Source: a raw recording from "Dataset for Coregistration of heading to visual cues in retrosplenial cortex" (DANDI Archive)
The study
The authors image calcium activity in retrosplenial cortex of awake, head-fixed mice inside an air-floated circular chamber with visual cues on its wall. A motor turns the chamber and the mouse walks with the floor, so its heading relative to the cues changes while its head stays still. They ask how this region aligns the sense of heading with visual landmarks.

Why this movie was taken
It is one of many recordings and was not chosen for what it shows. The session is labelled 'light fade'; whether the lights were on in this clip is not recorded. Female mouse SKKS090 (TITL-GCaMP6s, Slc17a7-Cre) expresses GCaMP6s in excitatory neurons (cell bodies and neuropil), brighter when a neuron fires. One two-photon fluorescence panel through a cranial window, 1.82 µm per pixel. The clip runs 0 to 53.7 s (180 frames, about 0.3 s each), an excerpt of a longer recording. Chamber still 0 to 3.8 s, then turning at about 20 degrees/s to the end; back at the starting heading at 22.3 and 40.6 s. Three raw frames averaged per frame, 2x2 binned, lightly smoothed, fixed contrast; motion and bleaching not corrected. Orientation may be rotated or mirrored.

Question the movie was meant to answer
Does the activity of individual neurons vary with chamber rotation or with the mouse's heading relative to the cues, and if so, how?

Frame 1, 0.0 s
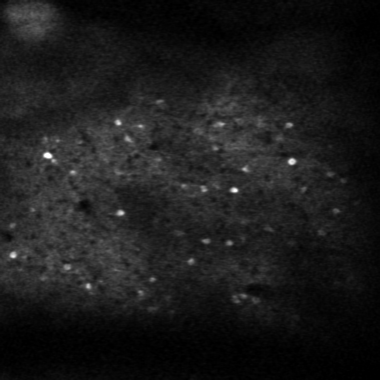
Excitatory neurons of the mouse retrosplenial cortex are resting in a sparse state: a few dozen cell bodies stand out brightly from a dim mesh of neuropil, while the many small dark gaps between them are probably somata with little calcium signal, or nuclei, which exclude GCaMP6s. The larger dark spots and the broader shaded area are probably blood vessels in the plane or casting shadows from above.

When one of these neurons fires, calcium enters through voltage-gated channels, binds GCaMP6s and raises its fluorescence for a second or more, so the signal trails the spikes. The neuropil signal pools dendrites and axons, including input from many cells beyond those resolved here.

In other work, retrosplenial cortex combines visual input with head-direction signals from the anterior thalamus, and some of its cells fire at particular headings. Turning the chamber will change the animal's heading relative to the cues and also make it walk, so heading, visual motion and locomotion may each drive cells. A heading-tuned cell should brighten again at the same heading on each lap.

The chamber is still now, making this a baseline. One frame cannot show whether the brightest cells are firing or simply carry more indicator or resting calcium.

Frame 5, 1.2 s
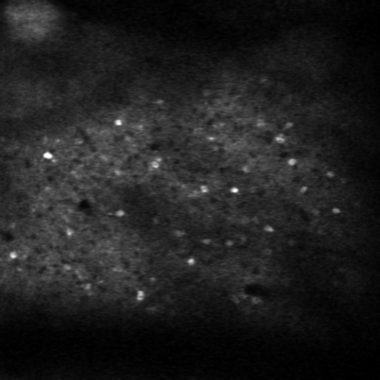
The set of active neurons is turning over while the chamber is still still, so rotation cannot be driving it. Two adjacent cells near the small dark vessel in the middle of the field rise from near background between 0.3 and 0.9 s and stay bright. A cell at the lower edge of the labelled tissue also brightens by 0.9 s, and others come up by 1.2 s. Rises over a few hundred milliseconds fit short bursts of spikes loading GCaMP6s with calcium.

Meanwhile, several cells bright at the start decline, the brightest far-side neuron and one near the lower border losing roughly 40 to 50% of their signal in 1.2 s, probably as calcium is pumped out after firing that preceded the clip. That partly answers the earlier question: those cells had been active, whereas the brightest near-side cell barely changes and may be persistently active or rich in indicator.

The staggered timing suggests spontaneous activity or activity tied to heading, posture or small movements. The neuropil also brightens by about 15% across the field by 0.9 s without visible displacement of the tissue, which probably reflects input shared by many cells; the opposite changes among somata argue against a focus shift as the cause.

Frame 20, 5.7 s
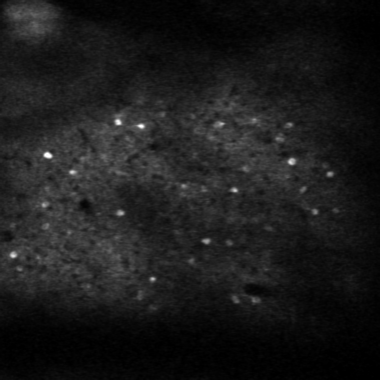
Starting to rotate recruits a new subset of excitatory neurons within about a second, while most of the field does not join in. At 4.2 s, just after the chamber starts, little has changed. By 4.8 s a cell beside the bright neuron at the upper tissue border has gone from faint to among the brightest, and one below the central shaded region and one beside the large lower vessel have also risen. The first two are still bright at 5.7 s, about 40 degrees into the turn. The brightest far-side neuron, which had faded almost throughout the rest period, also turns around at 4.8 s and triples its signal by 5.7 s. The onset of walking, visual motion, vestibular-free turning cues or arousal could each drive them, as could the new heading; only later laps can separate these.

Not all turnover belongs to rotation. The adjacent central pair loses most of its calcium signal, and the lower-edge cell about half after a second burst at 2.4 s, by about 4.2 s, and two cells toward the far side brighten at about 2.7 and 3.0 to 3.6 s. At 4.5 to 4.8 s the neuropil brightens by more than a tenth across the field while the brain jolts by about 2 µm, as expected if the animal starts to move; the cells that stay bright once the tissue settles are the ones most safely read as firing.

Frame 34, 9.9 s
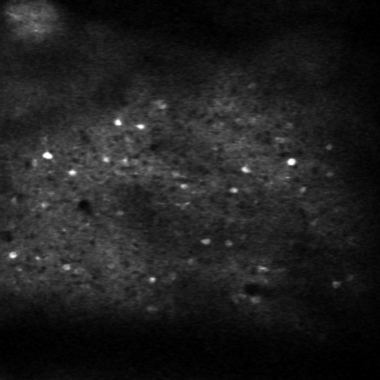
Steady rotation is now accompanied by a handover between excitatory neurons rather than a general rise in activity. The cell at the edge of the central shaded region, facing the small dark vessel, keeps losing the calcium signal it had carried since the rest period, falling by about half between 5.7 and 7.8 s, and several cells toward the far upper side also fade. Others replace them: the brightest far-side neuron jumps to its ceiling between 6.0 and 6.6 s, and a cell midway between the upper bright pair and the shaded region rises at 7.8 s, about 80 degrees into the turn, followed by its neighbour between 8.1 and 9.0 s. One above the large lower vessel appears by 8.4 s.

Such staggered recruitment would fit different preferred headings or cues, but one partial lap cannot distinguish this from spontaneous turnover. The cell recruited at rotation onset beside the bright upper neuron stays bright through about 120 degrees, making narrow heading tuning less likely and favouring a sustained drive such as walking, arousal or broad tuning.

A cell near the brightest one dims by 7.8 s, then brightens by 9.3 s, suggesting renewed firing. Thin streaks near the shaded region at 9.9 s may be active dendrites, or brain motion.

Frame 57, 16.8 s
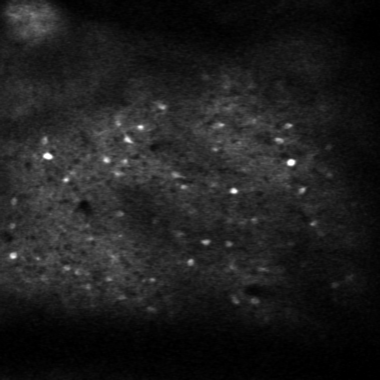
Constant rotation continues to pass activity from one small set of excitatory neurons to another, from about 120 to 255 degrees into the first lap. In the upper bright pair, the neuron that was already active at rest loses about half of its signal between 11.1 and 14.1 s and is faint by 16.8 s, while the partner recruited at rotation onset stays bright, so a field-wide loss of drive or focus cannot easily explain it. A cell above the shaded region's far side fades over the same period.

An elongated cell above the shaded region, with a short process, peaks near 12.3 s and then fades slowly, with a smaller second rise near 16 s. Above the small dark vessel, one cell gives way to its neighbour around 14.4 s. The vessel-facing cell at the edge of the shaded region, which had faded earlier, brightens again at 14.1 s, near 200 degrees, and declines over the next 3 s. A cell just below the upper pair switches on between 14.7 and 15.6 s, and one below the shaded region strengthens by 16.8 s.

Since walking and turning speed are probably fairly steady, heading or visible cues could set these onsets, but so could spontaneous turnover. The useful test is whether they recur about 18.3 s later. The thin streaks noted at 9.9 s have largely gone, fitting brief dendritic activity or a focus shift.

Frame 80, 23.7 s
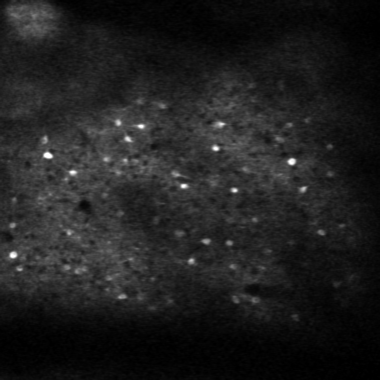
Excitatory neurons keep trading activity as the chamber completes its first lap at 22.3 s, and a new group fires just past the starting heading. A cell on the far side of the shaded region and one beside the elongated neuron jump from faint to bright between 22.8 and 23.4 s. A cell above the dark vessel on the near side brightens between 21.0 and 21.9 s, dims by 23.1 s and brightens again, while one below that vessel switches on at about 20.4 s. Rotation is already under way, so its onset cannot explain these rises; heading, a cue coming into view or spontaneous firing could.

The cells named at the same heading early in lap one were mostly others, giving no clear sign yet of a repeating heading code. The upper-pair neuron that faded earlier is bright again from about 18.9 s, near 290 degrees, and its partner stays visible throughout.

A cell between the upper pair and the shaded region peaks near 18.3 s then declines, and one below that region peaks near 20.4 s. A ring-shaped cell beside the midway pair, its dark nucleus outlined by GCaMP6s, fires briefly at 21.6 to 21.9 s, just before the starting heading, and has faded by 23.7 s. Several other cells dim toward 20.7 s and recover as the neuropil brightens by about a tenth across the field at 21.0 to 21.3 s, so a shared drive may lift them.

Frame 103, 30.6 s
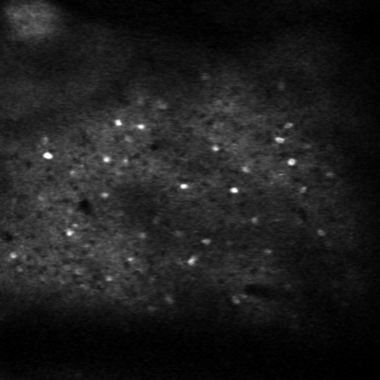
The second lap brings a first candidate for a repeating heading response, alongside clear failures to repeat. A neuron between the upper pair and the shaded region strengthens from 24.9 to 27 s and stays bright to about 29.4 s; its neighbour nearly doubles between 25.8 and 26.4 s. They are the cells that came on at 7.8 to 9.3 s, one lap earlier, near 80 to 100 degrees. This could reflect heading or a cue coming into view. However, the first cell had never gone dark in between and also peaked near 18 s, and its neighbour peaked near 21.6 s, so neither is confined to one heading and two matches may be chance.

By contrast, the elongated neuron that peaked at 12.3 s is almost silent at 30.6 s, roughly the same heading. Excitation of that cell evidently does not follow heading alone.

Turnover continues elsewhere: cells below the upper pair and above the dark vessel lose calcium signal by 26.1 s, one below the vessel fires repeatedly, and one near the lower border jumps at 27.0 s, then decays. The cell beside the elongated neuron dims to 28.2 s, then nearly doubles within 0.6 s and holds, which fits renewed firing better than a focus shift.

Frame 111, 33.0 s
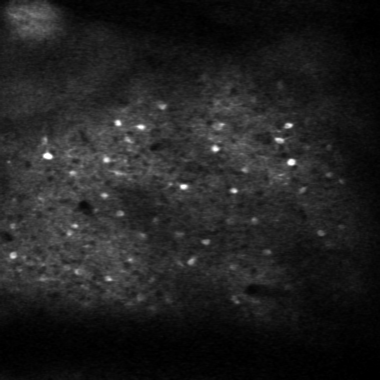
Second-lap rotation continues the handover between excitatory neurons, and further candidates for a heading-linked repeat appear. Below the small dark vessel, one neuron loses about half of its calcium signal across the interval as its immediate neighbour brightens modestly. The swap near 14.4 s, one lap earlier, involved a different pair above the vessel; this pair was silent then, so it is not a repeat. The cell just below the upper pair also strengthens at 32.7 to 33.0 s, about a lap after its first rise.

The neuron midway between the upper pair and the shaded region stays bright to about 210 degrees while its neighbour fades, so the first is broadly driven at best. A bright cell beyond the shaded region dims gradually.

At 33.0 s a far-side upper cell brightens sharply, and the vessel-facing cell at the edge of the shaded region appears, as it did at 14.1 s at nearly the same heading. The neuropil brightens by nearly a fifth across the field in the same 0.6 s. The tissue is hardly displaced and its fine texture is unchanged, while the midway cell and the bright cell beyond the shaded region do not brighten, so this looks more like input shared by many neurons, perhaps with arousal or movement, than a focus shift. It also means the rises may follow that shared event rather than heading.

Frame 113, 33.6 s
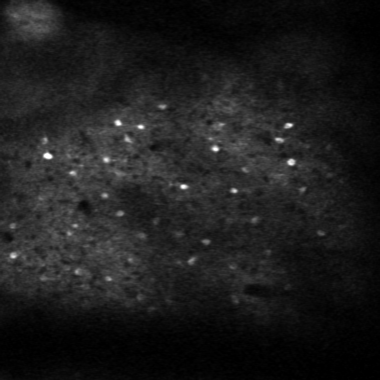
Little firing turnover is resolved in this 0.6 s, but one candidate for a heading-linked repeat gets stronger. The neuron just below the upper pair brightens further by 33.3 s and holds at 33.6 s, near 220 degrees, while many other cells dim. It first switched on between 14.7 and 15.6 s, almost exactly one lap earlier, which would fit drive from heading or from a cue coming into view, though two laps remain too few to exclude chance.

The simultaneous dimming is probably the end of the shared event rather than silencing of individual cells. The neuropil gives back most of its brief rise, and lower-border cells and the thin streak above the shaded region weaken with it. A fall over 0.6 s is compatible with calcium clearance, since GCaMP6s signals in other transgenic mice halve in roughly 0.4 to 0.65 s [PMC4177405], and the tissue does not visibly move back. The far-side upper pair and the cells bordering the shaded region remain bright, so their activity, or at least their calcium signal, persists.

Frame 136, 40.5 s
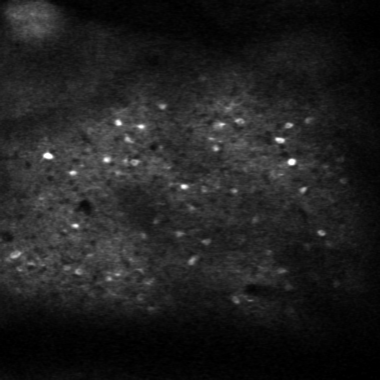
Turnover among excitatory neurons continues to the end of the second lap, and the best candidate for a heading-linked repeat is supported only in part. The neuron just below the upper pair climbs to a peak at 35.4 to 36.0 s, about 260 to 270 degrees, while the pair above it brightens little, so firing rather than focus probably drove the rise. It fades by 38.1 to 39.3 s, whereas on lap one it stayed bright past the starting heading. Onset recurs but duration does not.

Two cells bordering the shaded region near the vessel lose their calcium signal by 36.0 to 37.2 s, each over 2 to 3 s, as expected when firing stops. Below that vessel, the neuron that had been gaining on its neighbour now clearly outshines it. Two far-side cells strengthen between 34.8 and 37.2 s; one stays bright and the other wanes by 39.6 s before recovering.

Between 39.9 and 40.5 s, ring-shaped cells appear above the shaded region and among the upper far-side cells, GCaMP6s filling cytoplasm around dark nuclei. The former is the ring-shaped cell that fired at 21.6 to 21.9 s, about one lap earlier near the starting heading, so it becomes another candidate. It was silent at that heading during the rest period, however, and rose weakly near 100 degrees on lap one and 275 degrees on lap two, so heading alone would not explain it.

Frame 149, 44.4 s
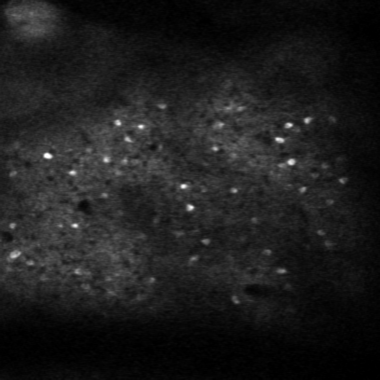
Early in the third lap, from the starting heading to about 75 degrees, excitatory neurons keep exchanging activity. Beyond the shaded region, one neuron climbs from faint at 41.1 s to bright by 42.6 s and gains further to 43.8 s, while its steadily bright neighbour changes little. This favours repeated firing, with GCaMP6s summing calcium from successive bursts, over a focus shift. The neuron was silent one lap earlier, when it was that neighbour and another far-side cell that jumped between 22.8 and 23.4 s, so this recruitment is not a repeat at the same heading.

The neuron below the upper pair more than doubles between 42.3 and 42.9 s, near 45 degrees, a heading far from its earlier rises, which weakens its case as a heading-driven cell. The pair midway to the shaded region does not rise by 44.4 s, but the heading at which it came on before is only now being reached. The ring-shaped cell there fades by about 43.2 s, as does the far-side ring-shaped cell, fitting brief firing.

Two other far-side cells strengthen and hold, one near the upper edge and one toward the outer border, while a cell lower on that side dims. Several lower-border cells also fade. Such opposite changes still argue against a single shared drive.

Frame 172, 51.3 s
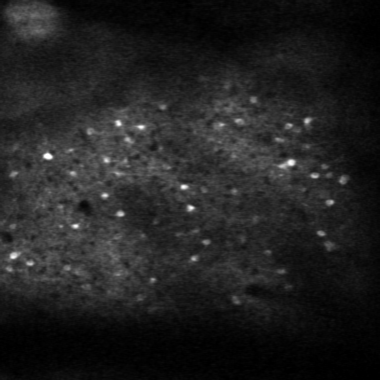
During the third lap, to about 210 degrees, excitatory neurons produce the closest repeats so far. The smaller midway cell between the upper pair and the shaded region doubles between 45.3 and 45.9 s, near 95 to 105 degrees, and its brighter neighbour peaks with it; both had risen at about 80 to 100 degrees on laps one and two. The vessel-facing cell at the edge of the shaded region appears faintly at 48.6 to 48.9 s, dims by 50.1 s, then quadruples in one 0.3 s step at 51.3 s, at almost the same heading as its rises at 14.1 and 33.0 s. Heading or a cue coming into view would fit both.

Neither match is clean. The midway cells have also risen at other headings, and the vessel-facing cell was bright at the starting heading during rest yet dark there on later laps. Its 51.3 s rise, like those before, coincides with a field-wide neuropil brightening of about a tenth. Such events come every few seconds, so one landing a lap later may be chance. The tissue does not visibly move.

Other neurons change independently: one near the brightest cell peaks at 46.5 s then fades, and far-side cells dim while outer-border neighbours strengthen. The neuron below the upper pair holds to 50.7 s and dims by 51.3 s, so its earlier rise has not yet recurred. Below the vessel, the dominant neuron dips at 48.0 to 48.9 s and recovers while its former partner stays silent.

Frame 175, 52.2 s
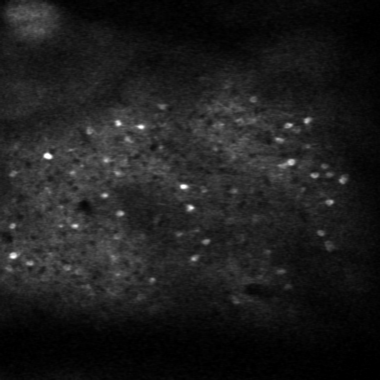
The latest candidate for a heading-linked repeat holds up as firing, although a shared event still accompanies it. The vessel-facing cell at the edge of the shaded region stays bright to 51.9 s and dips only slightly by 52.2 s, while the neuropil gives back the rise it made at 51.3 to 51.6 s. A brief focus change or field-wide brightening would have taken the cell down with it, so a burst of spikes, with calcium still bound to GCaMP6s, is the better reading.

A ring-shaped cell on the upper far side, which had brightened at 50.4 to 50.7 s, has faded by 51.6 s, and its neighbour dims too. Halving in about a second fits ordinary GCaMP6s decay after a short burst, as in other transgenic mice [PMC4177405], and the tissue stays in place. Lower-border cells and the streak above the shaded region weaken as the shared brightening ends, much as at 33.3 to 33.6 s, so many neurons and processes probably received a common input.

Against this dimming, a cell beside the vessel at the near-side border doubles by 51.6 s and holds, which probably reflects firing. The neuron below the upper pair dims slightly near 230 degrees, where it had brightened on lap two, further weakening its case as a heading-driven cell.

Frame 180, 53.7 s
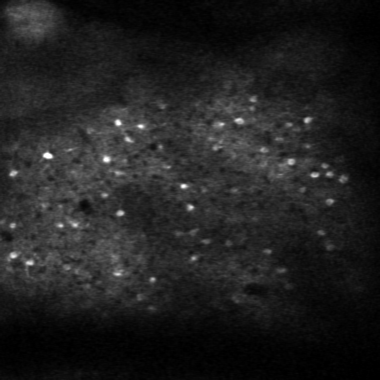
Excitatory neurons are still recruiting new partners as the chamber passes from about 230 to 255 degrees on lap three. One far-side upper neuron rises from a faint ring to bright by 53.1 s and its neighbour follows by 53.4 s, while farther toward that side two cells fade and a third loses its partner. The cell midway between the upper pair and the shaded region jumps between 53.1 and 53.4 s, just after one at the lower border. The far-side pair and the midway cell therefore add calcium at headings where they had not stood out together before, which speaks against a fixed order of firing around the lap.

The neuron below the upper pair strengthens at 53.4 to 53.7 s, while that pair barely changes. It comes later in the lap than its earlier onsets and reaches only about three fifths of its previous peaks, so it is at most a weak recurrence. The vessel-facing cell at the edge of the shaded region stays bright well beyond 210 degrees, unlike its 3 s decays on laps one and two. The neuropil brightens again as the clip ends, so a shared input may contribute to these rises.

The clip therefore shows neurons varying during rotation, with a few possible heading-linked repeats, but no reliable heading tuning. Motion-corrected traces over more laps would be needed.

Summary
Excitatory neurons of the retrosplenial cortex stay sparsely active throughout, and the active set changes over seconds while a few cells persist. Firing admits calcium, which GCaMP6s reports with a lag. Turnover began before the chamber moved: two central cells rose between 0.3 and 0.9 s and faded by about 3.6 to 4.2 s. Rotation started at 3.8 s, and by 4.8 s a few neurons had brightened, including the partner of the bright upper cell, while most of the field did not join.

During steady turning, cells exchanged activity at staggered times, as at 6.3 to 9.3 s, 11.1 to 15.6 s and 22.8 to 23.4 s. The proportion of cells active at once was about the same at rest and while turning. Laps two and three brought approximate repeats alongside failures, and by 53.7 s several outer far-side cells that were faint or absent at 0.0 s were bright. The neuropil also brightened briefly across the whole field every few seconds, from rest onward.

In other work, retrosplenial cortex combines visual landmarks with head-direction input relayed by the anterodorsal thalamus [PMC10932540]. Here heading, cues, walking, arousal and spontaneous firing remain entangled. The brain jolted by about 2 µm at rotation onset and shifted by 1 to 2 µm at several later moments, but the sharp rises at 33.0 and 51.3 s came without a visible shift.

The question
Partly. Individual neurons vary during rotation, and a few rise just after it starts (4.2 to 5.7 s), but similar turnover occurred at rest, and a single onset cannot establish cause. Reliable heading tuning is not shown. About 1 cell in 8 (17 of 143) repeated its time course across laps better than 95% of shuffled alignments, where 1 in 20 is expected by chance; in another recording from the same mouse about 3 in 10 did (29 of 93), so any heading signal in this clip is weak.

The best single candidate is the cell between the small dark vessel and the shaded region, which rose at 14.1, 33.0 and 51.3 s, near 200 to 215 degrees on all three laps. Yet it was bright at the starting heading during rest and dark there later, and all three rises coincide with field-wide neuropil events. The smaller midway cell rose near 80 to 105 degrees on each lap (8.1 to 9.0, 26.4 and 45.6 s) but at other headings too. The neuron below the upper pair rose at 14.7 to 15.6 s and about a lap later (32.7 to 35.4 s), then at 42.9 s and only weakly at 53.4 s, at quite different headings. The brighter midway neuron is bright at 9.9, 33.0, 44.4 and 53.7 s, so narrow tuning is unlikely.

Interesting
1. The partner of the bright upper neuron switches on within about a second of rotation onset and stays on to the end, while the upper neuron itself, active at rest, fades by half between 11.1 and 14.1 s and recovers by 18.9 s. The partner could follow walking or arousal rather than heading. Confidence is low with one onset. Repeated starts and stops, in light and darkness, with locomotion and pupil recorded, would test this.

2. Field-wide neuropil brightenings recur about every 2 to 5 s (19 in the clip, by roughly 5 to 15%), and about half of the cells examined tend to brighten with them, some strongly. They could be shared input linked to arousal or small movements, since many coincide with slight brain displacement, though an effect of focus is not excluded for all. I am confident of the signal, not of its cause. Face and paw video with local field potentials would separate these.

3. Several outer far-side neurons become bright late (compare 0.0, 33.0 and 53.7 s). This could be slow recruitment of a local group as the animal's state changes, or drift of the imaging plane, because the fine tissue texture there also changes slowly over the clip. A second, calcium-independent label and longer recordings would separate them.

4. The brightest near-side neuron stays bright at rest and at every heading shown, but its centre sits at the display ceiling throughout, so modest modulation would be hidden. It could fire tonically, or have high indicator expression or poor calcium handling. Targeted electrical recording, with a check for GCaMP6s in its nucleus, would distinguish these.

